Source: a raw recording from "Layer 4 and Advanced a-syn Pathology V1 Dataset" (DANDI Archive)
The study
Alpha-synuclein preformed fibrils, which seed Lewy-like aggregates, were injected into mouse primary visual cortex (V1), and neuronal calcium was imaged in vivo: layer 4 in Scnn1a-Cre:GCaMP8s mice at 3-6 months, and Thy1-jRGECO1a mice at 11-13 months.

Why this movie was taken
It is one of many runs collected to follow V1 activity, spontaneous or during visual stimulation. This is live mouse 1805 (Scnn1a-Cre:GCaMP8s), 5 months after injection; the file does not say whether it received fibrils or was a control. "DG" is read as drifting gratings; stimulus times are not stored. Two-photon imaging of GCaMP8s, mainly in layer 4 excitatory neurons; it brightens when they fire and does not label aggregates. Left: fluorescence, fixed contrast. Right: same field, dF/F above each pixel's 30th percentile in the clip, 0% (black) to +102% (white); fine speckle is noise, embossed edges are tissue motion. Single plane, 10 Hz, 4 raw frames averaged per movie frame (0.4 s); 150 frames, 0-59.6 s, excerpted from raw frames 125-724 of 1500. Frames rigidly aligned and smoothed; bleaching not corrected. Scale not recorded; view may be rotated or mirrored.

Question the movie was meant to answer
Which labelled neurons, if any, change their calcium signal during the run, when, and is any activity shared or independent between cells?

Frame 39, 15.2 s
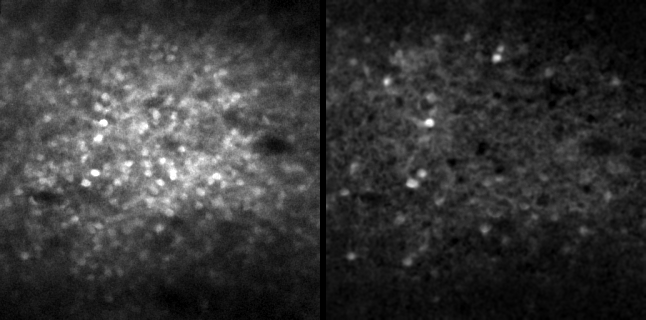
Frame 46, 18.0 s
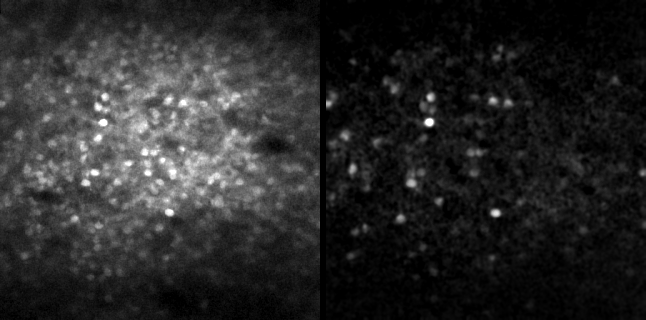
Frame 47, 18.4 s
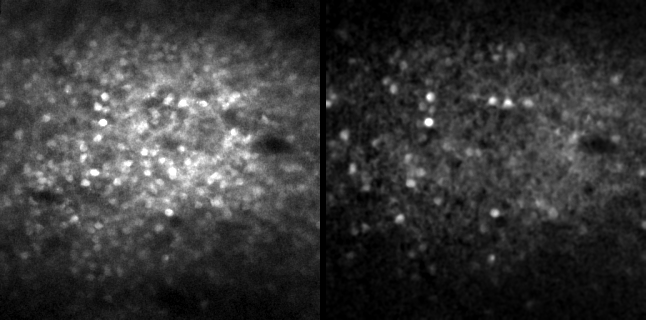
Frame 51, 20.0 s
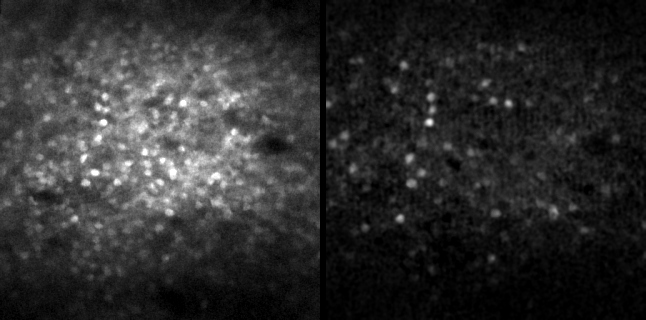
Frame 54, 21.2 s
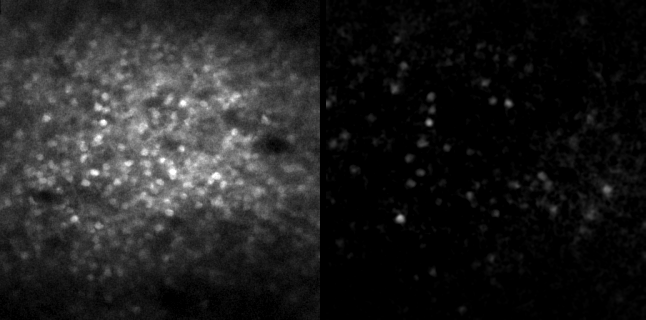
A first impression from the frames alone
Diffuse rises recur about every 4 s for much of the clip, and one neuron's bursts mostly fit the same spacing. The noted neuropil peaks at 15.2, 18.8-19.2, 22.4, 26.8, 30.4 and 34.4 s are 3.6-4.4 s apart. Later rises near 38.8, 42.4, 45.6 and 50.4 s continue roughly the same spacing. The small central neuron brightens at 23.2, 26.8, 30.4, 46.0 and 50.4 s, close to that grid, with 25.2 s an exception. The notes listed these peaks but did not test for a rhythm. A fixed grating trial cycle, an internal slow rhythm near 0.25 Hz, or aliased breathing could produce it: movie frames come at 2.5 Hz, so breathing slightly off that rate would fold to a slow beat, although averaging weakens it. The grid was found after the fact, and the peaks at 48.0 and 55.6 s fit poorly.

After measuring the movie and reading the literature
A hidden four-second stimulus clock in visual cortex
Visual cortex activity recurred about every 4.0 seconds in all five grating runs from four mice but not in the one no-stimulus run checked, so the rhythm is most likely the unrecorded timing of the visual stimulus rather than a brain rhythm or breathing.

What cannot be shown comes first. Stimulus times are not stored, the full raw run was unavailable, and the only spontaneous run is a month earlier. The grating cycle is therefore an inference from timing.

The reader saw diffuse brightenings about every 4 s and a central neuron that mostly kept time. The rhythm is real. Field-wide neuropil alone is modest evidence: its 3.93 s peak does not survive a search over all frequencies (p=0.13), although folding at 4 s explains 22% of variance (p=0.0014), and frames outside the reader's window have a similar phase. Several peaks, such as 48.0 s, fall off the grid. The central neuron is only weakly locked (p=0.018) and rides on two long plateaus the grid does not explain.

The cells decide it. The surround-subtracted pattern of 320 cells resembles itself at multiples of 4 s: comb correlation 0.80, at most 0.11 at other periods, none of 2000 surrogates as high. It appears in both halves of the clip, and 76/320 cells are individually locked at false discovery rate 0.1.

The same comb is in 5 of 5 grating movies from four mice, with periods of 3.98-4.02 s, and not in 1 of 1 spontaneous movie. Locked cells number 9 to 121 per grating movie, few in two of them, and 0/329 in the spontaneous run. That absence means something: a 4 s wave of 0.3 sd injected into 30% of its cells would have been detected, though a weaker one would not. Counted from recording start, neuropil phases cluster across grating movies (p=0.033, n=5); counted from clip start they do not (p=0.26). This favours an external clock over an internal rhythm, and over a codec or excerpting effect.

Breathing near 2.25 or 2.75 Hz would be cut to 10-12% by the four-frame averaging and would need to fold to the same period in every mouse. Sharpness has some 4 s structure in three movies, but the cell comb remains after regressing it out in 5 of 5. Screen light would add equal counts everywhere; instead the locked signal is 11 counts in the centre and about 2 in vessel gaps, consistent with out-of-focus fluorescence, a known contaminant.

Gratings driving neuropil and layer 4 cells is established (PMC5519560; PMC7092962). Five searches did not find the source paper. What is left is practical: a 4.0 s cycle can be recovered from these images and should be removed before reading synchrony as spontaneous. On/off timing, directions, tuning and any role of synuclein are untested.

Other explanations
Internal ~0.25 Hz cortical rhythm: about 4%. Against: near-equal period in 4 of 4 mice, absent in 1 of 1 spontaneous run with a measured sensitivity, phase clustering from recording start (p=0.033). For: only one spontaneous control, a month earlier; no stimulus log.
Aliased breathing or heartbeat: <1%. Raw 2.25 or 2.75 Hz would fold to 0.25 Hz, but 4-frame averaging leaves only 12% or 10% of it, and it would have to fold to the same period in four animals. Residual shifts show little 4 s comb (main 0.21 and 0.01; others -0.18 to 0.15) and correlate 0.05 with neuropil in main. A raw breathing peak could not be sought.
Focus change: about 1% as main cause. For: sharpness peaks near 0.246 Hz in main, 1999 and 1304 and has a comb of 0.29, 0.36 and 0.44 there. Against: sharpness is inversely tied to neuropil brightness, and the cell comb persists after regressing out sharpness, shift and neuropil in 5 of 5 grating movies (0.69, 0.74, 0.82, 0.43, 0.86).
Screen light leak: about 1% for cells. Locked amplitude scales with brightness (centre 11.0 counts of 259; right vessel gap 2.4 of 53; dark top 1.0 of 60), not a uniform addition, and uniform light cancels in surround subtraction. The reader's refuter (equal signal in gaps) is met in percent (4.6% versus 4.7% nearby) but not in counts, as out-of-focus fluorescence would give.
Laser-power ripple: about 1%. It would scale with brightness as seen, but locked percent ranges 1.7-5.9% over the field and cells lock at differing phases.
Codec, frame averaging or excerpting: <1%. A 10-frame codec cycle should appear in the spontaneous movie and be fixed in clip time; neither holds, and high-frequency residual shows no significant 10-frame phase in 6 of 6 movies (p 0.085-0.76).
Chance grid chosen afterwards: excluded by the period scan, surrogates and other movies.

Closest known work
Nearest: PMC5519560 (opened, selected passages), visually driven neuropil activity in mouse V1. Same: moving gratings strongly modulate neuropil and somata, neuropil more reliably. Differs: layer 2/3, OGB/GCaMP6s, 0.5-0.6 s gratings with 1.5 s gaps, known stimulus times, no synuclein study. What is left as new is only the recovered 4.0 s cycle of this dataset, not a biological finding.
PMC7092962 (opened, selected passages): about 90% of layer 4 cells respond to gratings; small-vessel fluorescence is used to estimate out-of-focus contamination (0.35-0.72 of neuropil), which explains signal in gaps here. Differs: trial times known.
PMC8643497 (opened, selected passages): two-photon calcium imaging after synuclein seeding, but striatal seeding and layer 2/3 of S1; no grating experiment in the passages read.
PMC6971207 (abstract only): layer 4 V1 calcium imaging with phase-reversing gratings.

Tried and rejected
Global neuropil spectrum alone: not significant over the full band in any of the 6 movies. Independent circular shifts per cell as a null: invalid, they keep each cell's own periodicity; replaced by cycle-jitter and time-warp nulls. Adjacent-frame pattern change by phase: null in main, p=0.62; significant in 1998 and 1304. Trial-identity (orientation) recurrence: split-half agreement is highest in the spontaneous run (0.84-0.89), and the comb after removing the phase mean is negative in all six movies, so no tuning is claimed. Off-cell points carry the comb in main, 1998 and 1304 (0.72, 0.83, 0.74) but weakly in 1805 DG b and 1999 (0.14, 0.26), so in three movies it is not confined to somata. First attempt failed on a software argument. Controls: injection into the spontaneous run recovers the signal above about 0.3 sd in 30% of cells. The per-cell null is conservative: 3/329 spontaneous cells at p<0.05 where about 16 are expected.

